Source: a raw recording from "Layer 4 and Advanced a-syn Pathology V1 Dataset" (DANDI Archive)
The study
Alpha-synuclein preformed fibrils, which seed Lewy-like aggregates, were injected into mouse primary visual cortex (V1). Neuronal calcium was imaged there in vivo, in layer 4 at 3-6 months after injection and, in other mice, at an advanced stage of pathology.

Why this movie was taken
It is one of many runs collected to follow V1 activity. Live Scnn1a-Cre:GCaMP8s mouse 1271, 5 months after injection; whether it received fibrils or was a control is not stated. Two-photon imaging of GCaMP8s, targeted mainly to layer 4 excitatory neurons; it brightens when they fire and does not label aggregates. The run is labelled DG, read as drifting gratings; stimulus times are not stored. Left: fluorescence, fixed contrast. Right: dF/F of the same field against each pixel's 30th percentile in this clip, black 0% to white +88%; fine speckle is noise, embossed edges are tissue motion. The clip is 0-59.6 s, 150 frames 0.4 s apart, each averaging 4 raw frames (10 Hz), so brief events are blurred. It is an excerpt (raw frames 365-964 of 1500), rigidly aligned and smoothed; bleaching is not corrected. Scale not recorded; orientation may be rotated or mirrored.

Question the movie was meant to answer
Which cells, if any, change in calcium signal during the visual stimulation run, when, and are any changes shared between cells?

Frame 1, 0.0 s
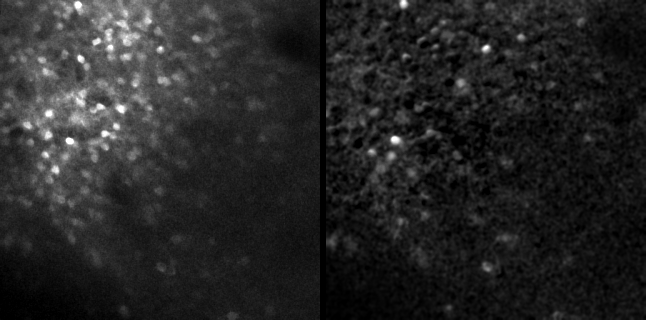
This is a population of neurons in the primary visual cortex of a live mouse, most of them probably layer 4 excitatory cells. Layer 4 receives visual input from the thalamus and passes it to other cortical layers. When one of these cells fires, calcium enters through voltage-gated channels and binds GCaMP8s, so its soma brightens and then fades as calcium is cleared. In mouse V1 generally, neurons prefer particular grating orientations and directions, and neighbours often differ, so a grating should recruit a scattered subset. The run asks which cells respond and whether they do so together. Fibril-seeded alpha-synuclein pathology could alter this, but this mouse's treatment is unknown and aggregates are unlabelled.

The clip opens partway through the run with sparse activity. Labelled somata crowd one side of the field and thin out across the rest, perhaps through uneven expression or tissue depth; dark gaps among them are probably vessels. Resting brightness mixes indicator level with calcium, so dF/F is the better guide. There, only a handful of somata stand well above their own baseline, including one strong cell with two weaker neighbours and several isolated cells far away, while most are quiet. Paired bright and dark rims reflect slight tissue motion. One frame cannot tell whether these cells share a visual drive or are active spontaneously.

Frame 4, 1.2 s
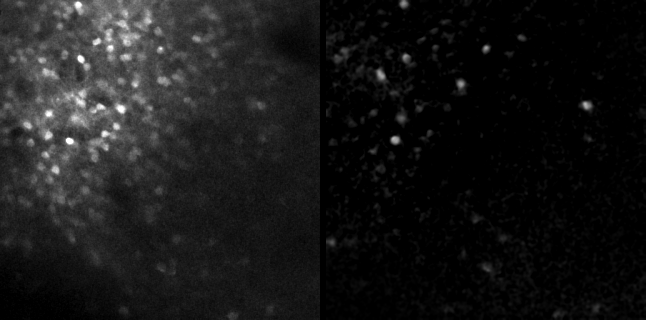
Activity passes from one small group of neurons to another, with no population-wide burst. The strong cell holds its calcium through 0.8 s and has dimmed by 1.2 s, while its two weaker neighbours have largely faded by 0.8 s. Meanwhile an isolated soma in the sparse region and one at the edge of the crowded region brighten together, peaking near 0.8 s. A cell just beside the strong one also peaks then, and another in the crowded region lights up only at 1.2 s. Overlapping but staggered transients could reflect differently tuned cells following a grating, or spontaneous firing; without stimulus times these cannot be separated.

The diffuse signal between somata also falls across the field by 1.2 s. Shared neuropil activity, from many axons and dendrites, may be waning, but slight axial movement could do the same, so part of the dimming common to several somata may not be their own. The late riser brightens against this fall, which makes its response more convincing.

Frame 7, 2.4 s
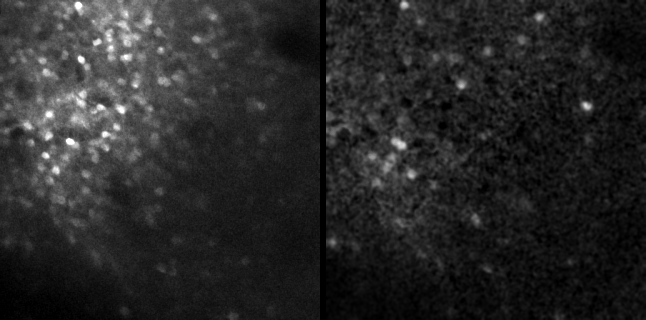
A local group of neurons in the crowded region now becomes active together, and a diffuse calcium signal rises around it and across the field. The strong cell from the start of the clip dims until 1.6 s, then brightens again at 2.0 s as a soma touching it joins in. A cell a short distance away starts at 1.6 s and is well up by 2.0 s, and several weaker neighbours are up by 2.4 s. Meanwhile the late riser from 1.2 s, still strong at 1.6 s, fades by 2.4 s against the rising background, so its decay is its own. Two more isolated cells stay bright, and a distant one switches on from 2.0 s.

The diffuse rise starts near the active group and by 2.4 s is field-wide, lifting fluorescence by a similar fraction in the crowded and sparse parts (about 12-16% above their low level). It probably reflects shared activity in axons and dendrites, perhaps a visual response or an arousal-related change, though axial motion remains possible. Some of the weaker neighbours' brightening may be this neuropil signal.

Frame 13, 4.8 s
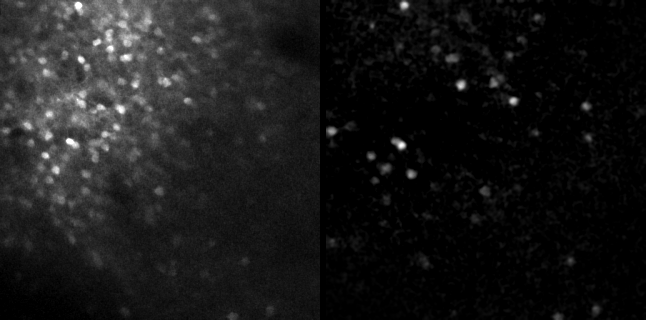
The local group keeps firing while the shared diffuse signal around it collapses, so somatic activity and background are partly separate. The touching pair stays bright throughout, and the nearby cell strengthens to a plateau from about 3.2 to 4.4 s before dimming. GCaMP8s generally decays within a few hundred milliseconds, so signals lasting over two seconds probably need repeated spiking. Several weaker neighbours stand out as the background falls, so their brightening was not only neuropil.

A second set is recruited later. A diffuse patch appears at the margin of the crowded region around 3.6-4.0 s, and somata there are distinct by 4.4 s as a cell at the field's edge and an already active cell also brighten. Local axons and dendrites may be driving that patch, or out-of-focus cells may contribute. Meanwhile one isolated cell fades.

The field-wide loss by 4.8 s fits waning shared input, although motion embossing at 4.0-4.4 s leaves a focus shift possible.

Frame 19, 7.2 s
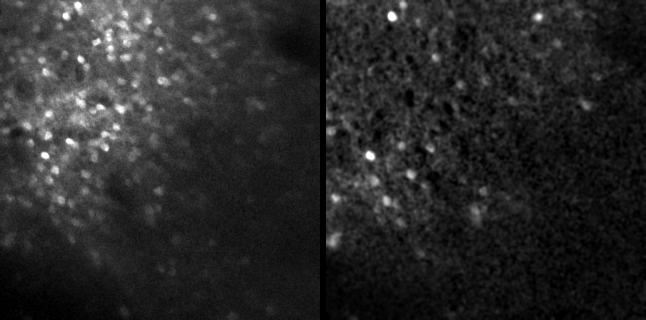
The active set turns over: the first ensemble winds down and a partly new one takes over, some of it in the same neighbourhood. The touching pair fades gradually from 4.8 to 6.8 s, and the plateau cell and two isolated cells also decline, consistent with falling spike rates. From 5.6 s, two widely separated somata near one edge of the field start together. One is newly active and stays strong; the other, the distant cell already active at 2.0-4.4 s, dims by 6.8 s and brightens again. Shared onset therefore does not mean shared firing.

Also at 5.6 s, a soma lower in the crowded region and an edge cell brighten as the diffuse signal makes a small, brief rise across the field. By 6.0-6.4 s that rise has gone elsewhere, but a patch around these cells persists, which fits local neuropil activity better than a whole-field focus shift.

The diffuse signal then rises field-wide from 6.8 to 7.2 s, a little over 4 s after its first rise, and a weaker neighbour from 4.8 s that had faded flares abruptly. Shared input probably returns, perhaps with another grating, although streaky embossing at 6.8 s leaves motion possible and two rises do not establish a rhythm.

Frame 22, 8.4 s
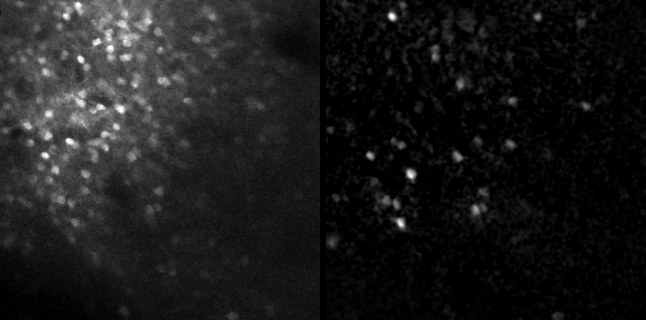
A partly new set of neurons becomes active as the shared diffuse signal falls away. That signal drops sharply by 7.6 s and is almost gone by 8.4 s, so the second rise was briefer than the first. If gratings drive these rises, successive stimuli may recruit the local axons and dendrites for different times; an arousal- or movement-related input, or a focus shift, could also shorten one.

The cell that flared at 7.2 s fades steadily from 7.6 s, probably as its spiking drops and calcium is cleared. A nearby soma dims at 7.6 s, then climbs to its strongest of this interval by 8.4 s, while another lower in the crowded region brightens sharply at 7.6-8.0 s. Several scattered cells toward the sparse side also strengthen by 8.4 s. Rising against a falling background, they are probably driven by their own spiking. One soma near the field's edge stays bright throughout, so turnover is incomplete. The staggered onsets could reflect different tuning or spontaneous firing.

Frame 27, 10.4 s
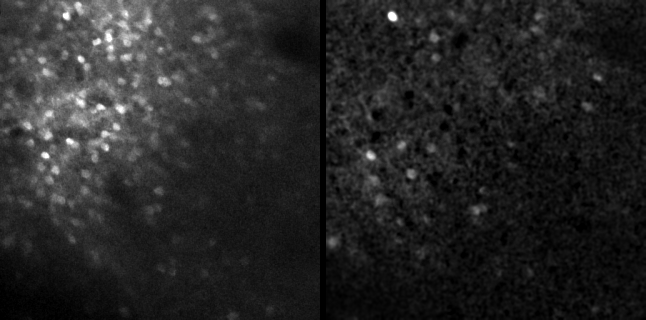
The population falls nearly silent, then the shared diffuse signal returns abruptly. The strongest cell at 8.4 s loses most of its signal by 8.8 s, and the one that brightened at 8.0 s fades over the next second, as do most scattered cells, probably as spiking stops and calcium is cleared. The diffuse signal is also low from 9.2 to 10.0 s, so part of this dimming may be shared. The soma near the field's edge stays bright throughout, and a small sparse-side group persists more weakly. These cells therefore do not depend on the shared signal.

By 10.4 s, the diffuse signal has risen within one frame, by about 12% across crowded and sparse parts alike, and a soma that had almost faded flares with it. Several soma-sized spots stay dark, many matching cells bright at rest, so those neurons probably did not join in. This favours neuropil input over a focus shift, although a high resting signal also shrinks their dF/F. The three large rises begin near 2.0, 6.8 and 10.4 s, roughly 4 s apart, with only a small one between. That spacing begins to look like a repeating stimulus reaching the whole local network, although three rises are few.

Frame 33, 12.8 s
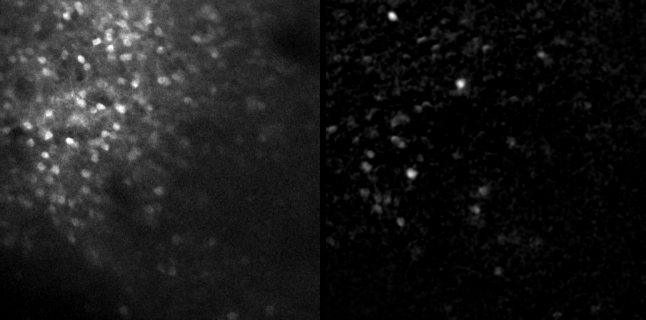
The neurons hand activity from one cell to another again, while the shared diffuse signal stays high across the field until 12.0 s and then collapses. The cell that flared at 10.4 s peaks at 10.8 s and declines over the next two seconds. A sparse-side soma switches on at 10.8 s and fades at a similar rate. Each sits in a brighter diffuse patch at 10.8 s, far apart, so regional axon and dendrite activity probably adds to the field-wide rise.

In the crowded region, a soma that had been moderately active strengthens to a peak around 12.0-12.4 s, and a cell at its margin, quiet since about 8.8 s, starts abruptly at 12.0 s and is still bright at 12.8 s. Both stand out as the background drops, so their calcium probably reflects their own spiking. The margin cell was also strongest near 0.8 and 4.4 s and rose weakly at 8.0 s. It therefore tends to fire about every 4 s, as the diffuse signal falls. A stimulus-locked response that comes later in the cycle than the neuropil response would do this. Embossed edges at 12.4-12.8 s mean motion may deepen the general dimming. The soma near the field's edge remains bright throughout, probably from sustained firing.

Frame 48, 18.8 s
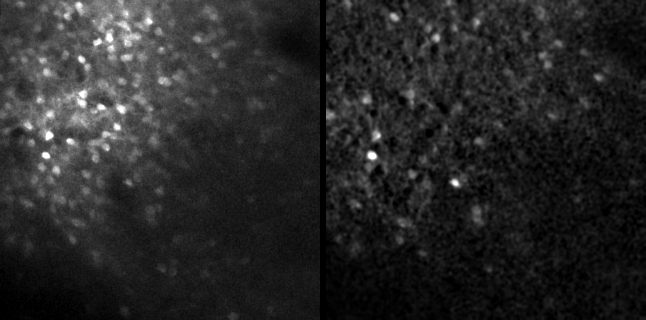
Activity passes to a partly new set of neurons, and some fire again within seconds. The two crowded-region cells active at 12.8 s fade first. By 14.8 s three others are bright together: the crowded-region cell that had flared at 7.2 and 10.4 s, one nearer the field's edge and one toward the sparse side. They then diverge: the sparse-side cell is quiet at 16.0-16.8 s, when the edge-side cell brightens again but the crowded-region cell weakens. The latter is strongest from 17.6 s, as the sparse-side cell returns, and both are bright at 18.8 s. The sparse-side cell's peaks, near 14.8 and 18.4 s, are again almost 4 s apart, which suggests a repeated stimulus, though two coincidences do not show it.

A distant edge cell fires at 15.6-17.2 s, then fades. The persistently bright cell near the field's edge weakens from 15.6 s to 17.6 s and partly recovers, so its firing is not constant.

The diffuse signal rises at 14.0 s and again at 18.4-18.8 s, keeping roughly the earlier 4 s spacing, with a smaller rise at 16.8-17.2 s and a collapse at 17.6 s while the crowded-region cell peaks. A beat in neuropil across the field, with somata that join at different moments or not at all, fits shared visual input sampled by differently tuned cells.

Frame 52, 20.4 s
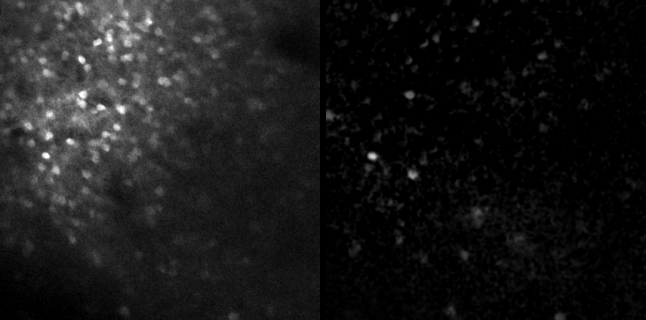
The pair bright together at 18.8 s separates again, as it did before. The sparse-side cell has faded markedly by 19.2 s, is weak at 19.6-20.0 s and is almost gone by 20.4 s, whereas the crowded-region cell stays strong and declines slowly through 20.4 s. Its firing probably continues, since GCaMP8s would otherwise fade faster; any shared drive therefore does not set how long each cell responds. Two other somata, one in the crowded region and one far toward the sparse side, peak near 19.2 s and then fade.

The diffuse signal weakens at 19.6 s, holds briefly at 20.0 s and collapses by 20.4 s across most of the field, leaving only a faint patch on the sparse side. This is the falling phase of the beat seen before, so neuropil activity is probably ending with its shared input, but crescent-edged somata at 20.4 s make a tissue shift a real contributor. Two crowded-region somata, weak until then, stand out against this drop. The lower one brightens most clearly, probably from new spiking, though a focus change could contribute.

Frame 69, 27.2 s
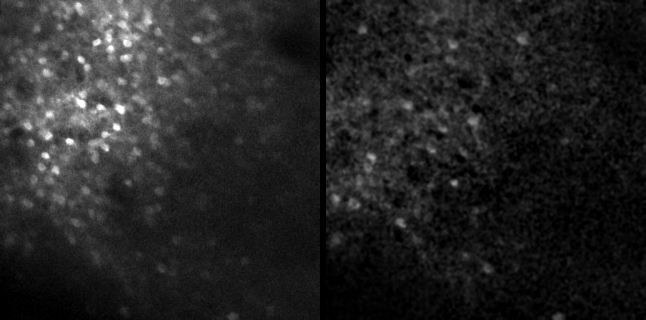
Neurons go through two quiet spells separated by staggered firing, and the shared diffuse signal returns on its earlier beat. The crowded-region somata bright at 20.4 s have mostly faded by 21.6 s. One cell at the field's edge, also active early in the clip, instead becomes strong and stays bright through 24.0 s, fading over the following seconds, which suggests sustained spiking. A crowded-region soma is bright at 24.0 s and weaker at 24.8 s, though embossing then makes its size uncertain.

Two nearby somata at the crowded region's lower margin are weakly active together at 21.6-22.8 s, nearly silent at 24.8 s and active again from 25.2 s, one very strongly at 26.0 s. The stronger is the sparse-side cell that peaked near 14.8 and 18.4 s, so its episodes keep coming about 4 s apart, with very different strengths. By 27.2 s it has dropped sharply and its partner is no longer distinct. They may share input, but respond with different strengths.

The diffuse signal makes a small rise at 22.4-22.8 s, then covers the field by 27.2 s, strongest in the crowded region, around dark soma-sized spots. Both rises continue the roughly 4 s spacing, which fits repeated neuropil input, probably visual. The strong burst began while this signal was low, so somatic firing and the shared signal remain separable.

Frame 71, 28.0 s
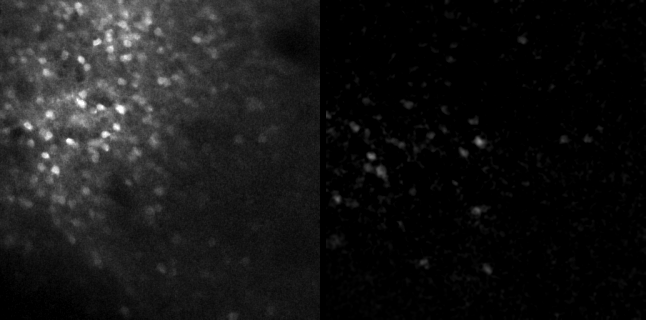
A scattered set of neurons switches on as the shared diffuse signal begins its collapse. By 27.6 s one soma in the crowded region, one at its sparse-side margin, the weaker lower-margin neighbour from 26.0 s and two neighbouring cells out in the sparse region have all brightened within one frame. Most are modest responses, and the number starting together is no larger than in several earlier frames, but the spread fits a common input such as a grating reaching similarly tuned cells. Spontaneous co-firing remains possible.

The cells then diverge: the sparse-region pair and the crowded-region soma are clearly weaker by 28.0 s, whereas the margin cell remains distinct. Two further crowded-region somata, already bright at 27.6 s within the glow, stand out at 28.0 s chiefly because the background has gone. The lower-margin cell that burst at 26.0 s has almost gone silent.

The diffuse signal retreats to the middle of the crowded region by 27.6 s, then nearly vanishes, the same fall that has followed each earlier rise. That uneven retreat favours waning neuropil activity, but crescent-edged somata mean a tissue shift may exaggerate the final drop.

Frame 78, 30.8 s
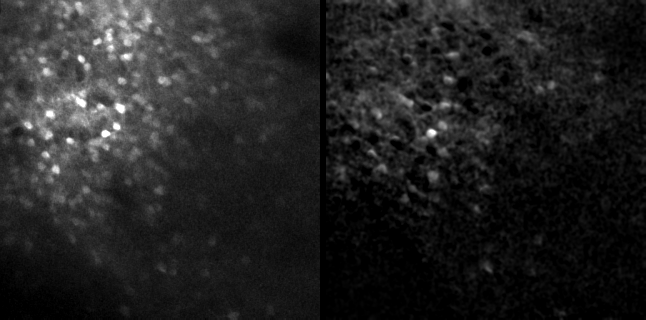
One neuron in the middle of the crowded region takes over as the dominant responder while the earlier co-active set disperses. The margin cell and most of its partners fade by 28.8 s. The central cell is distinct by 29.6 s, becomes much stronger at 30.0-30.4 s and stays bright at 30.8 s, probably through repeated spiking. A sparse-side soma, faint from 28.4 s, instead peaks at 29.2-29.6 s and declines as the central cell climbs, so they do not share a time course. Two neighbouring crowded-region cells active at 28.0 s weaken, then brighten together again at 30.0-30.4 s. That recurrence suggests partly shared input, visual or spontaneous.

The diffuse signal rises at 30.0 s, contracts to one side of the crowded region at 30.4 s, then returns broadly at 30.8 s, close to 4 s after the previous rise. The rhythm favours repeated visual input to the neuropil. The central cell remains strong throughout, so it is not simply following neuropil. At 30.8 s many dark soma-sized spots have bright rims, indicating tissue displacement; in this frame they cannot be read as silent neurons.

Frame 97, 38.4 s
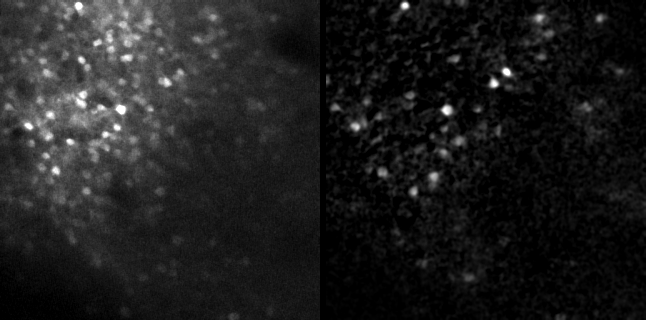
A scattered ensemble in the crowded region and toward its sparse side takes over as the central neuron winds down. The central cell dims, brightens again at 34.0 s as a neighbour fires strongly beside it, and is lost by 37.2 s, probably as its spiking tapers. Two neighbouring somata low in the crowded region are both active at 32.0 s, but the weaker becomes the stronger by 35.2-36.0 s, then fades while its partner persists, so neighbours again keep separate time courses. A cell nearer the field's edge fades by 34.4 s and fires again strongly at 36.0-37.2 s.

Between 36.8 and 37.2 s more somata switch on together than at any earlier moment, including three that had been quiet. By 38.4 s one of these has dimmed, one has strengthened and one has gained an equally bright neighbour, while distant cells have joined. This spread could reflect common grating input to similarly tuned cells, or spontaneous co-firing; embossing leaves the weaker responses uncertain.

The diffuse signal stays broad and strong from 34.8 to 36.4 s, falls by 37.6 s and makes only a small return at 38.0 s. Its spacing is looser here than before. The strongest new cells brighten despite that loss, so their calcium is probably their own.

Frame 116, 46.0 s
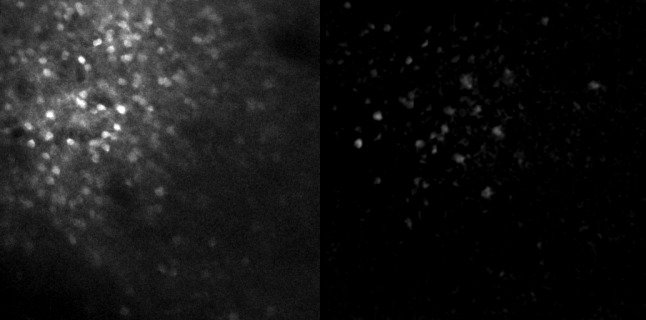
A new ensemble in the crowded region fires together and then winds down, leaving the population close to silent. The margin pair active at 38.4 s fades through 40.8 s, one cell sooner than the other. Around 40.8-41.2 s several crowded-region cells start within two frames while the diffuse signal is still low. One, already moderately active, is very strong by 41.2 s. Another nearby follows, and a touching pair below them, one of which had burst at 26.0 s, and an isolated sparse-side cell are bright by 42.4 s. This could be shared grating input or spontaneous co-firing.

Their declines differ: the isolated cell is lost by 43.6 s and the touching pair by 44.8 s, while the strong neuron stays high at 43.6 s and then fades. A lower cell is strongest only at 43.2-43.6 s, and one near the field's edge brightens slightly between 44.8 and 46.0 s against the general fall, probably from its own spiking.

The diffuse signal broadens at 42.4-43.2 s, about 4 s after its small rise at 38.0 s, and is almost gone by 44.8-46.0 s. The ensemble therefore starts before the neuropil rise rather than being driven up with it. Waning neuropil activity is likely in the late fall, but displacement or focus may add to it.

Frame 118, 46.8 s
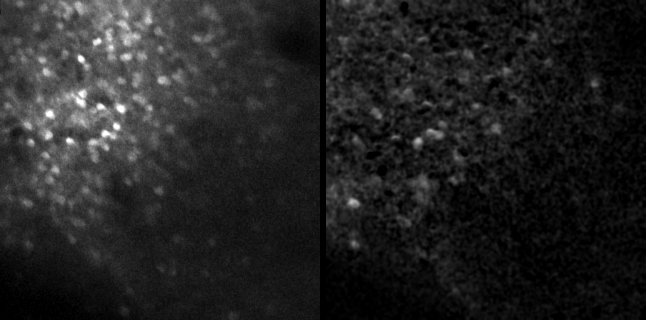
The shared diffuse signal returns to the near-silent population as a few neurons change places. It rises across the field within one frame at 46.4 s and is still raised in crowded and sparse parts alike at 46.8 s, by about 7-9% over the local low level. This comes about 4 s after the rise at 42.4 s, as repeated visual input to axons and dendrites would. Somata are streaked and rimmed, so a small tissue shift accompanies it. The mouse may have moved, and locomotion and arousal generally raise V1 activity, but the timing makes a stimulus the simpler explanation.

Individual cells do not all follow. Two somata near the field's edge, the brightest at 46.0 s, lose contrast by 46.8 s, as does an isolated one at the lower margin, although displacement may exaggerate these losses. A central soma and a touching pair beside it strengthen instead. Two lower edge cells, faint at 46.4 s, stand out by 46.8 s, one strongly. This fits new spiking from shared input, but motion makes the weaker response uncertain.

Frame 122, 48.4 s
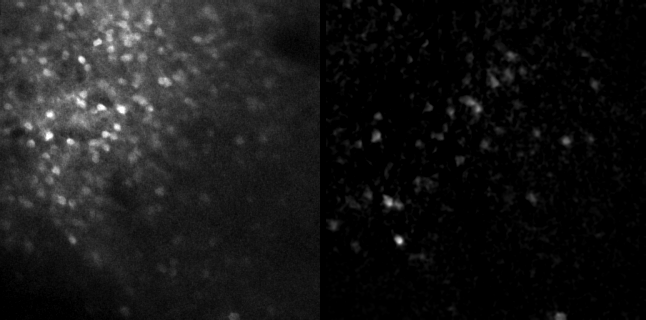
The central group and the two lower edge cells hand activity over to a new scattered set. The central soma and its touching pair dim at 47.2 s, are distinct again at 47.6 s and have nearly faded by 48.4 s, while both edge cells have largely gone by 47.6-48.0 s, probably as spiking stops and calcium is cleared.

A neuron at the crowded region's lower margin switches on within one frame at 47.6 s and stays bright through 48.4 s. Repeated spiking probably sustains it. Others follow: adjacent somata above it and another pair toward the sparse side are distinct by 48.0 s, and an isolated sparse-side cell strengthens by 48.4 s. These staggered starts fit differently timed responses to common input, or spontaneous firing.

The diffuse signal weakens, partly returns at 48.0 s and then collapses. The margin cell stays bright throughout, so its calcium is not simply neuropil; streaked tissue at 48.0 s and angular somata at 48.4 s leave weaker changes uncertain.

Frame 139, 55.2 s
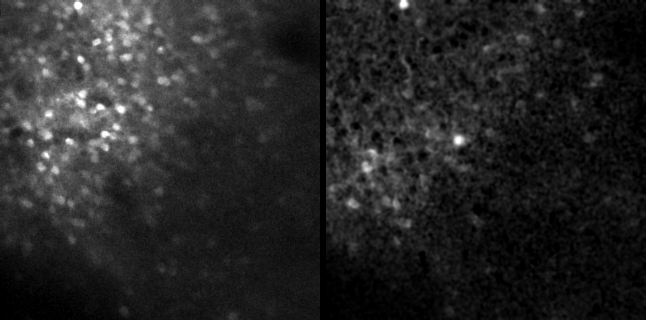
A partly new set of crowded-region neurons fires, then the population goes nearly quiet before a few cells flare as the shared diffuse signal returns. By 49.6 s a central pair and a soma at the sparse-side margin are bright, joined by a second close pair between them. The central site and a cell near the field's edge are strong at 51.6-52.0 s, while the margin soma rises and falls, so their overlap may reflect common input but their time courses differ. The lower-margin cell from 48.4 s weakens but is still visible at 54.0 s, probably from intermittent spiking.

At 52.8 s somata and background drop together; waning activity is likely, but so abrupt a shared loss also fits a focus shift. The adjacent pair above the lower-margin cell persists through it.

A soma faint at 54.0 s and a distant edge cell, the one active at 21-25 s, are distinct from 54.4 s and very bright by 55.2 s. The diffuse signal rises a little at 54.4 s and strongly at 55.2 s, most in the crowded region, where the dark soma-sized spots look rounder and less embossed than before, which favours neuropil activity. It had made only small, irregular rises at 49-52 s, so the shared response is not equally strong in every cycle.

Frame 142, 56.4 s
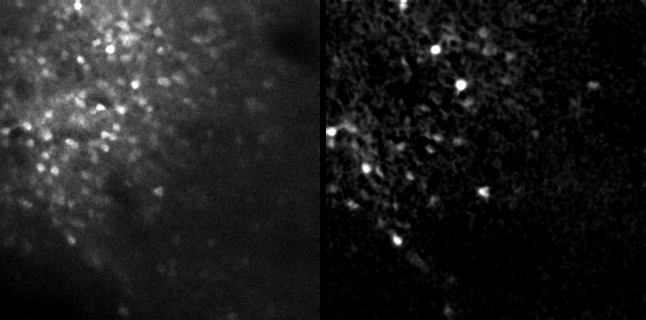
A widely scattered set of neurons now starts firing nearly together as the shared diffuse signal declines. The soma that flared at 55.2 s loses about half its signal by 55.6 s but stays moderately active, so its strongest burst was brief. A lower-margin cell comes on at 55.6 s. By 56.0 s two crowded-region somata, a field-edge cell and an isolated sparse-side cell have joined it, while a soma already moderately active strengthens. The two crowded-region cells climb further by 56.4 s, but the sparse-side cell does not. One of these two and the field-edge cell also brightened together at 4.4, 12.0-12.4 and 24.0-24.4 s, intervals close to 8, 12 and 32 s. Such a recurring pair at multiples of about 4 s fits a grating reaching similarly tuned neurons; chance co-firing is less likely but not excluded.

The diffuse signal becomes patchy, then nearly vanishes by 56.4 s. Waning neuropil activity probably contributes, but thin crescents beside several somata mean tissue displacement may deepen the loss. The thin bright extension from the field-edge cell could be a calcium-filled dendrite, or displacement along the dark, probably vascular gap beside it.

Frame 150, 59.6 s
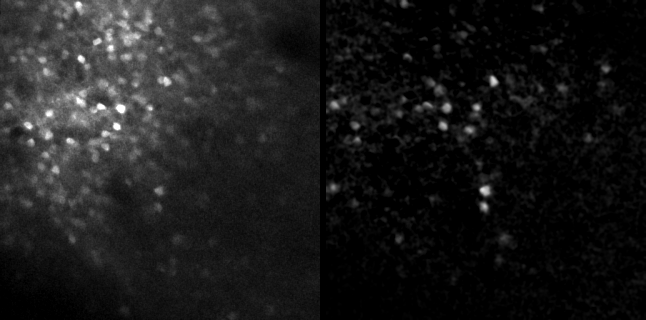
The clustered ensemble disperses, and a second group in and beside the crowded region takes over before the clip ends. The two crowded-region somata and the field-edge cell fade from 56.8 s, while the lower-margin cell declines more slowly. By 57.6 s a central pair and a soma at the sparse-side margin are bright against an almost absent diffuse signal, so their calcium is probably their own. The central pair weakens overall but remains active at 59.6 s, suggesting continued spiking. The margin soma and the isolated sparse-side cell, which spans both groups, both dim by 58.4 s and recover at 58.8 s; a soma adjacent to the isolated cell becomes distinct only by 59.2-59.6 s.

The diffuse signal returns at 58.8-59.2 s, on the sparse side as well, then weakens. Its streaky texture leaves motion possible, but it again comes about 4 s after the previous main rise.

Across the clip the diffuse signal keeps a 4 s beat, and about a third of the somata carry the same period, some peaking with the neuropil and others about 1.5-2 s later. That fits partly shared input, probably from repeated gratings, reaching cells with different response times. Durations usually differ, and many cells show no beat, so spontaneous activity also contributes.

